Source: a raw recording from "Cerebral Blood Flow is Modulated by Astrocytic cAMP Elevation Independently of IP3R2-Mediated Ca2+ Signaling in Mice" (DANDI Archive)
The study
The authors ask whether a rise in astrocyte cAMP changes blood-vessel diameter in mouse cortex, and whether this needs calcium release through the IP3 receptor type 2 (IP3R2). AAV delivers bPAC, a bacterial enzyme that makes cAMP under blue light, to astrocytes; IP3R2 knockouts, startle and whisker stimulation serve as comparisons.

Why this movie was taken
It is one of many recordings of bPAC mice given a 1 s blue-light pulse, in IP3R2 wild types and knockouts; it was not chosen for what it shows. This is an awake wild-type female, 18 weeks. Somatosensory cortex is seen from above with a one-photon macroscope. Astrocytic Pink Flamindo brightens as cAMP rises; vessels are dark and single cells are not resolved. Left: fluorescence, fixed contrast. Right: smoothed brightness change from the first 18 s (mid-grey none, white brighter, black dimmer; -12% to +12%). Blood volume, movement and bleaching also change brightness; neither motion nor bleaching was corrected. Blue light is on from 18.9 to 19.9 s; the even flash then is light leaking into the camera. The clip is an excerpt of 0 to 119.2 s, 150 frames, four raw frames averaged in each (about 0.8 s apart). Scale not recorded; orientation may be rotated or mirrored.

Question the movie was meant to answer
Do astrocyte cAMP signal and vessel appearance change around the blue-light pulse, and if so where, when and in which direction?

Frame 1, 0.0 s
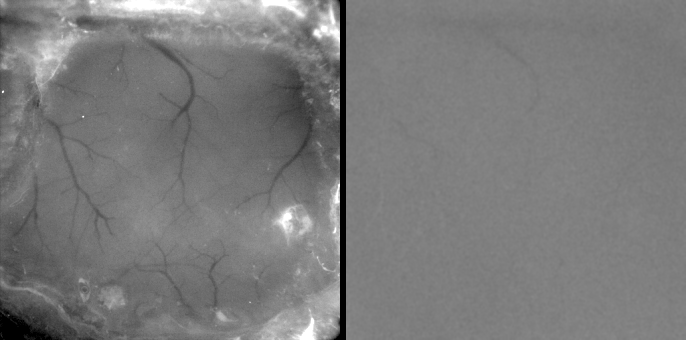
Astrocytes tile this somatosensory cortex beneath a branching network of surface vessels, and their endfeet wrap the vessels that dive into the tissue. Astrocyte cAMP normally reflects a balance between adenylyl cyclases, driven in awake mice largely by noradrenaline and other Gs-coupled signals, and the phosphodiesterases that break it down. Vessel diameter is set separately, by smooth muscle and pericytes that neurons, endothelium and probably astrocytes all influence. Here bPAC will let blue light make cAMP inside astrocytes directly, bypassing their receptors. This wild type keeps IP3R2, so calcium release from astrocyte stores remains available if cAMP engages it.

Before the light, the cortex is close to its resting state. Pink Flamindo gives a diffuse glow summed over many astrocytes, and haemoglobin absorption makes the surface vessels stand out as dark trees. The brightness change is nearly zero across the parenchyma, so astrocyte cAMP is near its baseline average. Only the large vessel near the window's edge and a branch to one side are faintly darker than baseline, by less than half a percent, which could mean slightly more blood in them or a slight focus change in this awake animal. The intensely bright patches near the margins are probably uneven expression or altered tissue; their brightness alone does not indicate high cAMP.

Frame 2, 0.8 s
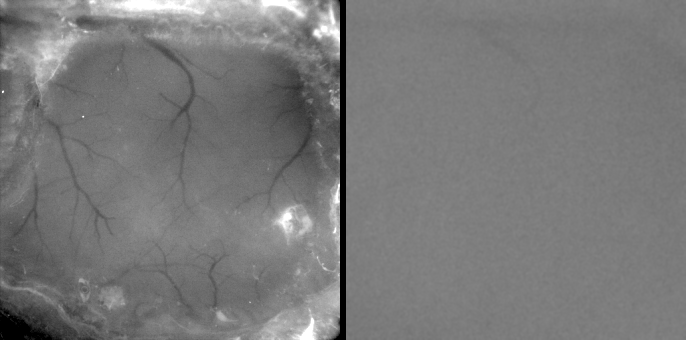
The cortex stays at rest: over 0.8 s astrocyte cAMP shows no resolvable change. Pink Flamindo remains within about a percent of its baseline across the parenchyma. The field is very slightly dimmer than before, but this is too small and uniform to read as a fall in cAMP, and a little more blood in the tissue or lamp flicker would look the same.

The surface vessels keep their branching and apparent width. The faint darkening along the side branch has nearly gone, while that along the large central vessel is softer and more diffuse. The vessels have not moved sideways, so this fits a small fluctuation in blood content or focus better than a sustained dilation. Heartbeat and breathing are faster than one frame and should largely average out. This sets the resting variability against which any response to bPAC must be judged.

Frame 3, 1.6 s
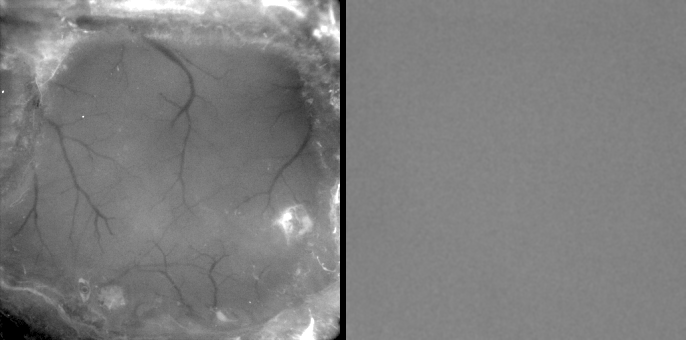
The cortex remains at rest, with no astrocyte cAMP event. Pink Flamindo has drifted back up by roughly a percent or less, evenly across parenchyma and vessels, reversing the slight dimming of the previous frame. Astrocytes over the whole window would be unlikely to raise cAMP in such unison within 0.8 s, so this is probably a small fluctuation in tissue blood volume or in the lamp.

The faint darkening along the large central vessel has now gone, and its width and branching look the same as before. Its disappearance within a second or two fits a passing change in blood content or focus and argues against a lasting dilation. No change in vessel tone can be resolved, and swings of about a percent that reverse between frames belong to the resting state.

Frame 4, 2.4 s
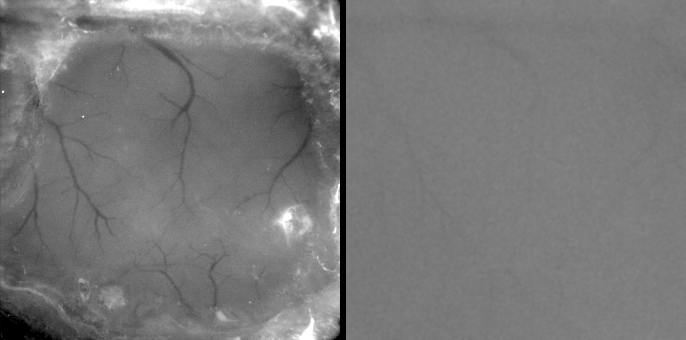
The cortex is still at rest, with a small vascular fluctuation and no sign of an astrocyte cAMP event. Pink Flamindo has slipped by up to about a percent across the whole window, within the swings already seen, while faint darkening has returned along the large central vessel and now also traces the tree to one side of it.

The darkening follows the vessels themselves, without the bright edge beside a dark one that a sideways brain shift should leave. A passing rise in blood content would dim both large vessels and capillary-rich tissue. A small change of focus fits too, because fine bright structures tend to gain contrast when vessels look darker at rest. Both could follow spontaneous vessel tone or small body movements. No vessel is measurably wider, so this is not evidence of dilation.

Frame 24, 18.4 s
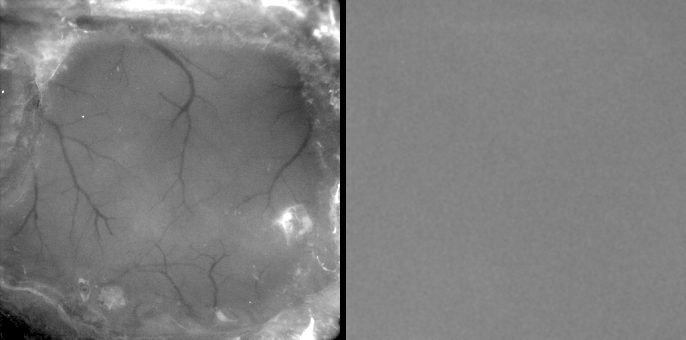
The cortex is at rest just before bPAC is activated, but the resting interval contained one clear spontaneous episode. At about 10-14 s the side margin brightened by up to 1.7%, the interior dimmed briefly by about 1%, and the central, side and lower vessel trees turned brighter than the tissue around them. No light had been given, and fine bright structures softened as this vessel brightening peaked, so movement with a slight focus change is likely, perhaps with an arousal-linked change in blood. It shows how far vessel appearance can swing without bPAC.

The episode is over by 18.4 s: the vessel trees have merged back into the change map and Pink Flamindo is within about half a percent of baseline, so astrocyte cAMP production and breakdown appear roughly balanced. Because the reference is the average of these same 18 s, a value near zero partly follows from how it was calculated. Still, the tissue has not drifted from start to end, so bleaching has been small or offset by another slow change.

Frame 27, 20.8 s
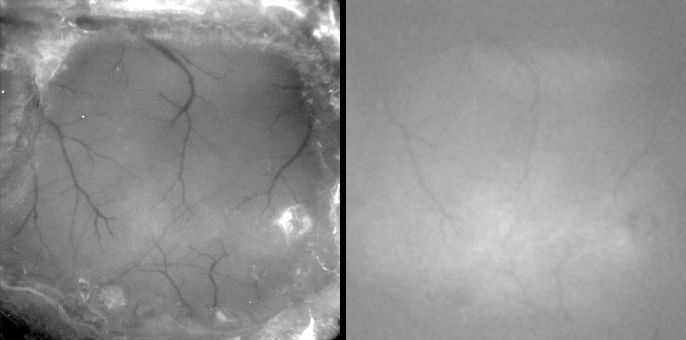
Astrocytes have probably begun to accumulate cAMP after the blue-light pulse. Now that the pulse has ended, Pink Flamindo remains roughly 6-8% above baseline in the brightest central-to-lower parenchyma, about 3-4% in upper and mid cortex and 0.5-2.5% at the margins, well beyond the resting swings. bPAC makes cAMP directly, so a rise within seconds is plausible; the uneven pattern probably reflects where bPAC, sensor and blue light overlap best.

This brightening is already weaker than just after the pulse. That early part may include residual leaked light, or a blue-light effect on the fluorophore. Pink Flamindo is built on mApple, and the related R-GECO1 is photoactivated by blue light with a half-life under a second (PMC3586699), but Pink Flamindo without bPAC responded little in cultured cells (PMC5544736).

Surface vessels appear as dark trees because they sit about 0.5-1 percentage point below the astrocyte-rich tissue around them. They may simply brighten less, or also hold more blood. They show no measurable widening, so dilation is not established.

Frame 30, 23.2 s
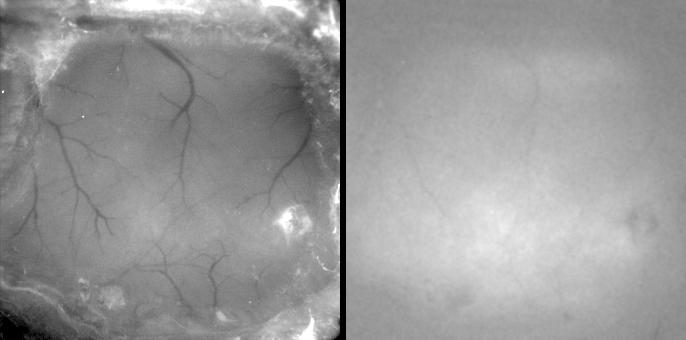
Astrocytes are probably still accumulating cAMP three seconds after the light ended. Pink Flamindo has climbed from about 6-8% to roughly 8-9% above baseline in the central-to-lower parenchyma, while the margins reach about 1-3.5%. Leaked light, or a blue-light effect on the fluorophore, should only fade, so this renewed rise favours cAMP: bPAC activity outlasts light, decaying with a time constant near 10 s in oocyte extracts (PMC8522238), and synthesis may still outpace phosphodiesterases. Roughly a percent of the gain also appears at weakly responding margins, so blood or focus may supply part of it. The intensely bright patch beside this region brightens less than its surroundings, suggesting altered or sensor-poor tissue.

The vessel trees remain darker than the tissue in the change map, though fainter than at 20.8 s. If they were dark only because they brighten less than astrocytes, they should stand out more as the sensor signal grows; slightly lower blood content or slight defocus probably offsets this. Vessel widths look unchanged, so neither dilation nor constriction is established.

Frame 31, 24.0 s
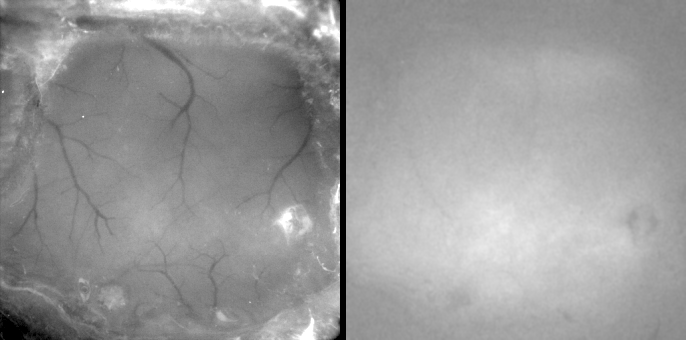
Astrocyte cAMP probably stays raised four seconds after the pulse, with little further rise. Pink Flamindo remains about 8-9% above baseline in the central-to-lower parenchyma and much lower at the margins. Any gain since 23.2 s is within the roughly one-percent swings seen at rest, so I cannot tell a slow climb from a plateau. The stable regional pattern suggests that residual bPAC activity and slow cAMP breakdown are holding the level in the same astrocytes, with no wave spreading between cells. The altered patch still brightens less than the tissue around it.

The vessel trees have faded further but remain faintly darker than the parenchyma beside them. Much of the light over a vessel probably scatters from surrounding astrocytes, so vessels brighten almost as much as the tissue. The fading could be a small fall in their blood content, or a slight focus change of the kind seen at rest. Vessel widths look unchanged, so neither constriction nor dilation is established.

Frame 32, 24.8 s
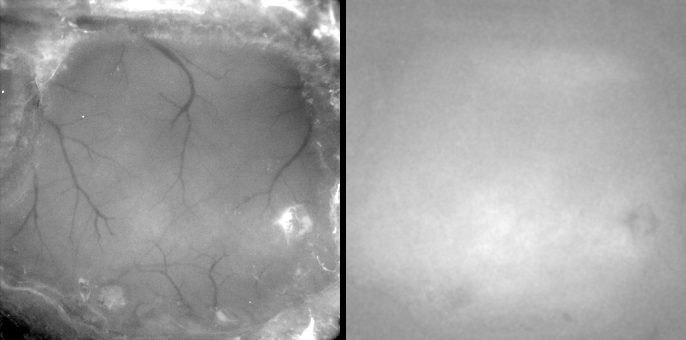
Astrocyte cAMP probably remains raised nearly five seconds after the pulse. Pink Flamindo reaches about 9% in the central-to-lower parenchyma, peaking at 10% in its brightest part. However, the extra percent since 24.0 s appears almost everywhere, including upper cortex and margins that respond weakly, so most of this last step is probably blood or focus rather than new cAMP. The central-to-lower region still leads, with no moving front, which fits each astrocyte keeping the cAMP made by its own bPAC rather than a signal passing between cells.

The last faint trace of the central vessel has almost gone from the change map. Its loss together with the field-wide gain fits a small fall in blood content or a slight focus change. The vessels are not brighter than the tissue beside them and keep their apparent width, so neither constriction nor dilation is established.

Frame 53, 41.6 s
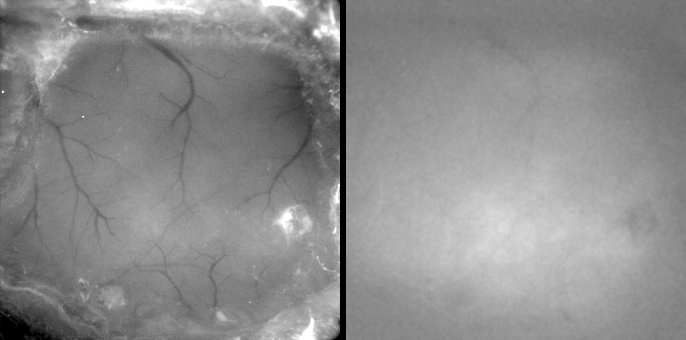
Astrocyte cAMP probably remains raised but is now past its peak, about 22 s after the pulse. Pink Flamindo held at about 8-9% in the central-to-lower parenchyma until roughly 34 s and has since fallen to about 7%, still the highest in the window. With bPAC activity fading, phosphodiesterases should now outpace synthesis. However, clearance alone should cost most signal where cAMP was highest, whereas the upper cortex dims more and one side margin is now near or slightly below baseline. More blood in the tissue, or bleaching, probably contributes.

The vessels have also changed: from about 26 s the trees became darker than the tissue again and stayed so, with the central vessel about 1-1.4 percentage points below its surroundings up to now. Its contrast persisted while the nearby upper signal roughly halved, so weaker sensor brightening alone does not explain it, and fine bright structures did not sharpen, which argues against focus. More blood in the vessels is plausible. Measured widths stay within a few percent of rest, so a small dilation is possible but not established.

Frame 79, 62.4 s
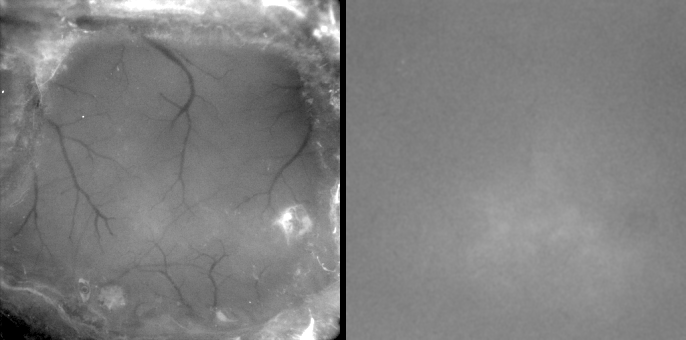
Astrocytes have probably cleared most of the bPAC-driven cAMP by about 43 s after the pulse. Pink Flamindo has fallen from roughly 7% to about 2-3% above baseline in the central-to-lower parenchyma, passing half its plateau near 54 s, while the upper cortex is back at baseline. Unlike the decline up to 41.6 s, the loss is largest where the signal was highest, as expected if phosphodiesterases remove cAMP after bPAC activity has decayed. Bleaching or slow blood-volume changes may still contribute. The weak, patchy residual lies within the region that responded most strongly, without spreading outward.

The vessel darkening faded gradually to near baseline by about 55 s, as the sensor signal fell. Then, between 55 and 58 s, a margin brightened, the whole field dimmed by 1.5-2% within about 1.6 s and partly recovered, and the vessel trees flashed brighter than the tissue. This repeats the episode at 10-14 s before any light, so movement, focus or an arousal-linked blood change is likelier than sudden cAMP clearance. By 62.4 s the trees are nearly invisible again and widths look unchanged.

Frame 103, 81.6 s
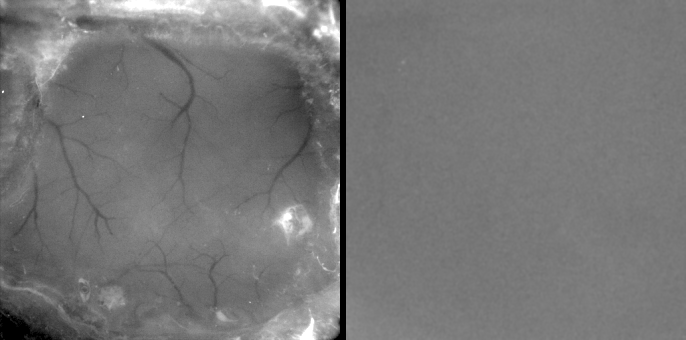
Astrocyte cAMP has probably returned close to its resting level about a minute after the pulse. Pink Flamindo has lost the last 2% or so of regional brightening, and the central-to-lower cortex that responded most now matches its surroundings, within about a percent of baseline. The loss of this regional contrast suggests that bPAC activity has largely ended and phosphodiesterases have cleared the excess cAMP. It also argues against permanent photoactivation of the sensor, although a slowly reversing blue-light effect on it could fade similarly. The whole field now sits very slightly below baseline; bleaching or slightly more tissue blood could produce this without cAMP falling below rest, and could hide a small residual elevation.

The surface vessels keep their width and branching and do not stand out in the change map, so no lasting dilation or constriction is evident as cAMP recovers. A small diameter change would escape detection here.

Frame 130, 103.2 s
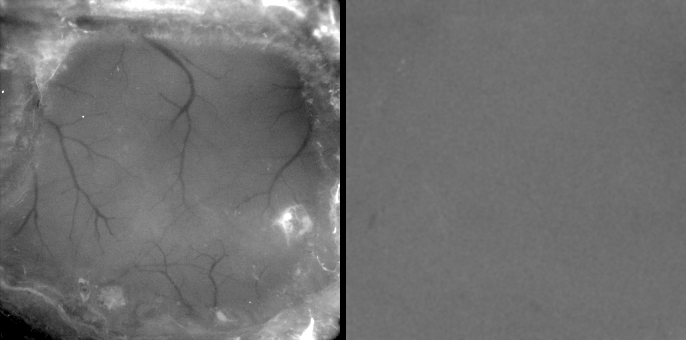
Astrocyte cAMP probably remains near rest about 83 s after the pulse, with no second rise and no regional pattern left from the bPAC response. Pink Flamindo has slipped by roughly another percent, to about 1.5-2% below baseline, and has done so almost equally in the cortex that responded and in the margins that hardly did. A fall in cAMP below rest, for instance from phosphodiesterases still stimulated after the surge, should be strongest where cAMP had risen most. Gradual bleaching or slightly more tissue blood therefore explains the even dimming better, though little drift was visible before the light and a small undershoot could be hidden within it.

The main vessel trees turned faintly brighter than the tissue around 88 s and again at 93-98 s, then faded back, as they did spontaneously before the light. In contrast, one short segment of a small vessel near the side margin has been darker than its surroundings since about 93 s. It has not moved and neighbouring vessels do not darken with it, so it probably holds more blood or has widened slightly. This local change is not evidence of a general late dilation.

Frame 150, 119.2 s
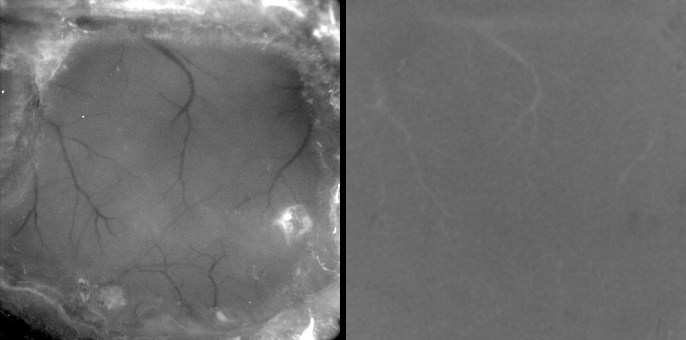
Astrocyte cAMP probably remains near rest about 99 s after the pulse, while the surface vessels go through another brief fluctuation. Pink Flamindo lies about 2% below baseline across the parenchyma, without the regional pattern of the bPAC response. At 116-117 s a brightening along the upper cortex and side margin faded within about 2 s, too fast and too unlike that pattern to suggest a second cAMP rise.

As it faded, the interior dimmed by a further percent or so and the central vessel and side trees stood out brighter than the tissue. The same sequence occurred at 10-14 s, before any light, and near 55-58 s, so it is probably a recurring movement, focus or arousal-linked blood change rather than a late bPAC effect. Less blood from mild constriction could contribute, but no narrowing is measurable. The dark marginal segment noted at 103.2 s varies in strength but persists to the end in the same place, so a local rise in its blood content or calibre is likelier than a tissue shift.

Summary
Astrocyte cAMP reflects adenylyl cyclase synthesis against phosphodiesterase breakdown; bPAC lets blue light drive synthesis directly. Smooth muscle and pericytes set vessel diameter separately. Until 18.4 s Pink Flamindo varied by about a percent across most of the cortex, with one spontaneous episode at 10-14 s in which the vessels looked brighter than the tissue. After the 18.9-19.9 s pulse, astrocytes probably accumulated cAMP: central-to-lower parenchyma was 6-8% above baseline at 20.8 s and 9-10% around 25 s, with margins much lower. Continued rise after light fits residual bPAC activity, and no front spread between astrocytes. The signal held at 8-9% to about 34 s, fell to 7% by 41.6 s and 2-3% by 62.4 s, and the regional pattern had gone by 81.6 s, as expected if phosphodiesterases cleared the excess. A repeat recording in this mouse shows nearly the same map and time course. Later even dimming to about -2% fits bleaching or more blood. The main surface vessels changed faintly in brightness, never measurably in width.

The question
Partly. The astrocyte signal clearly rises after the pulse, most in central-to-lower cortex, and declines over about a minute, with half the plateau lost near 54 s. Its timing and persistence favour cAMP: the related R-GECO1 loses its blue-light activation within seconds (PMC3586699), and Pink Flamindo without bPAC responds little to blue light in cells (PMC5544736). A sensor-only control in this tissue is not available, and blood absorption is not excluded.

Vessels became darker than the tissue after the pulse, faded at 24-25 s, were darkest from 26 to about 42 s and returned near baseline by about 55 s. This exceeds most resting darkening and is not explained by focus alone, but vessels may simply brighten less than astrocyte-rich tissue, or hold more blood. Brief relative brightening at 10-14, 55-58 and 116-119 s includes an episode before light, so it is not specific to bPAC. Neither dilation nor constriction is established, and diameter changes of a few percent would be missed. One wild-type recording cannot test IP3R2.

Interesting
1. At 62.4 s, patchy brightening persists within central-to-lower cortex after the upper cortex has recovered. Astrocytes there may have made more cAMP or cleared it more slowly; I am confident of the pattern, not the cause. Mapping bPAC and sensor expression, varying light dose and inhibiting phosphodiesterases would help.

2. The central vessel stays relatively dark from 26 to 42 s while the upper cortical signal around it roughly halves. Extra blood or a small dilation could do this; confidence in dilation is low. Two-photon diameter measurements with labelled plasma, and light without bPAC, would test it.

3. Three times, at 10-14, 55-58 and 116-119 s, a margin brightens, the interior dims by 1-2% and vessels turn relatively bright within seconds. The abrupt step near 56 s in the kymograph belongs to one of these and partly recovers, so it is not sudden cAMP clearance. Movement, focus or arousal-linked blood changes are likely; behavioural video, a cAMP-insensitive reference and reflectance at a haemoglobin isosbestic wavelength could separate them.

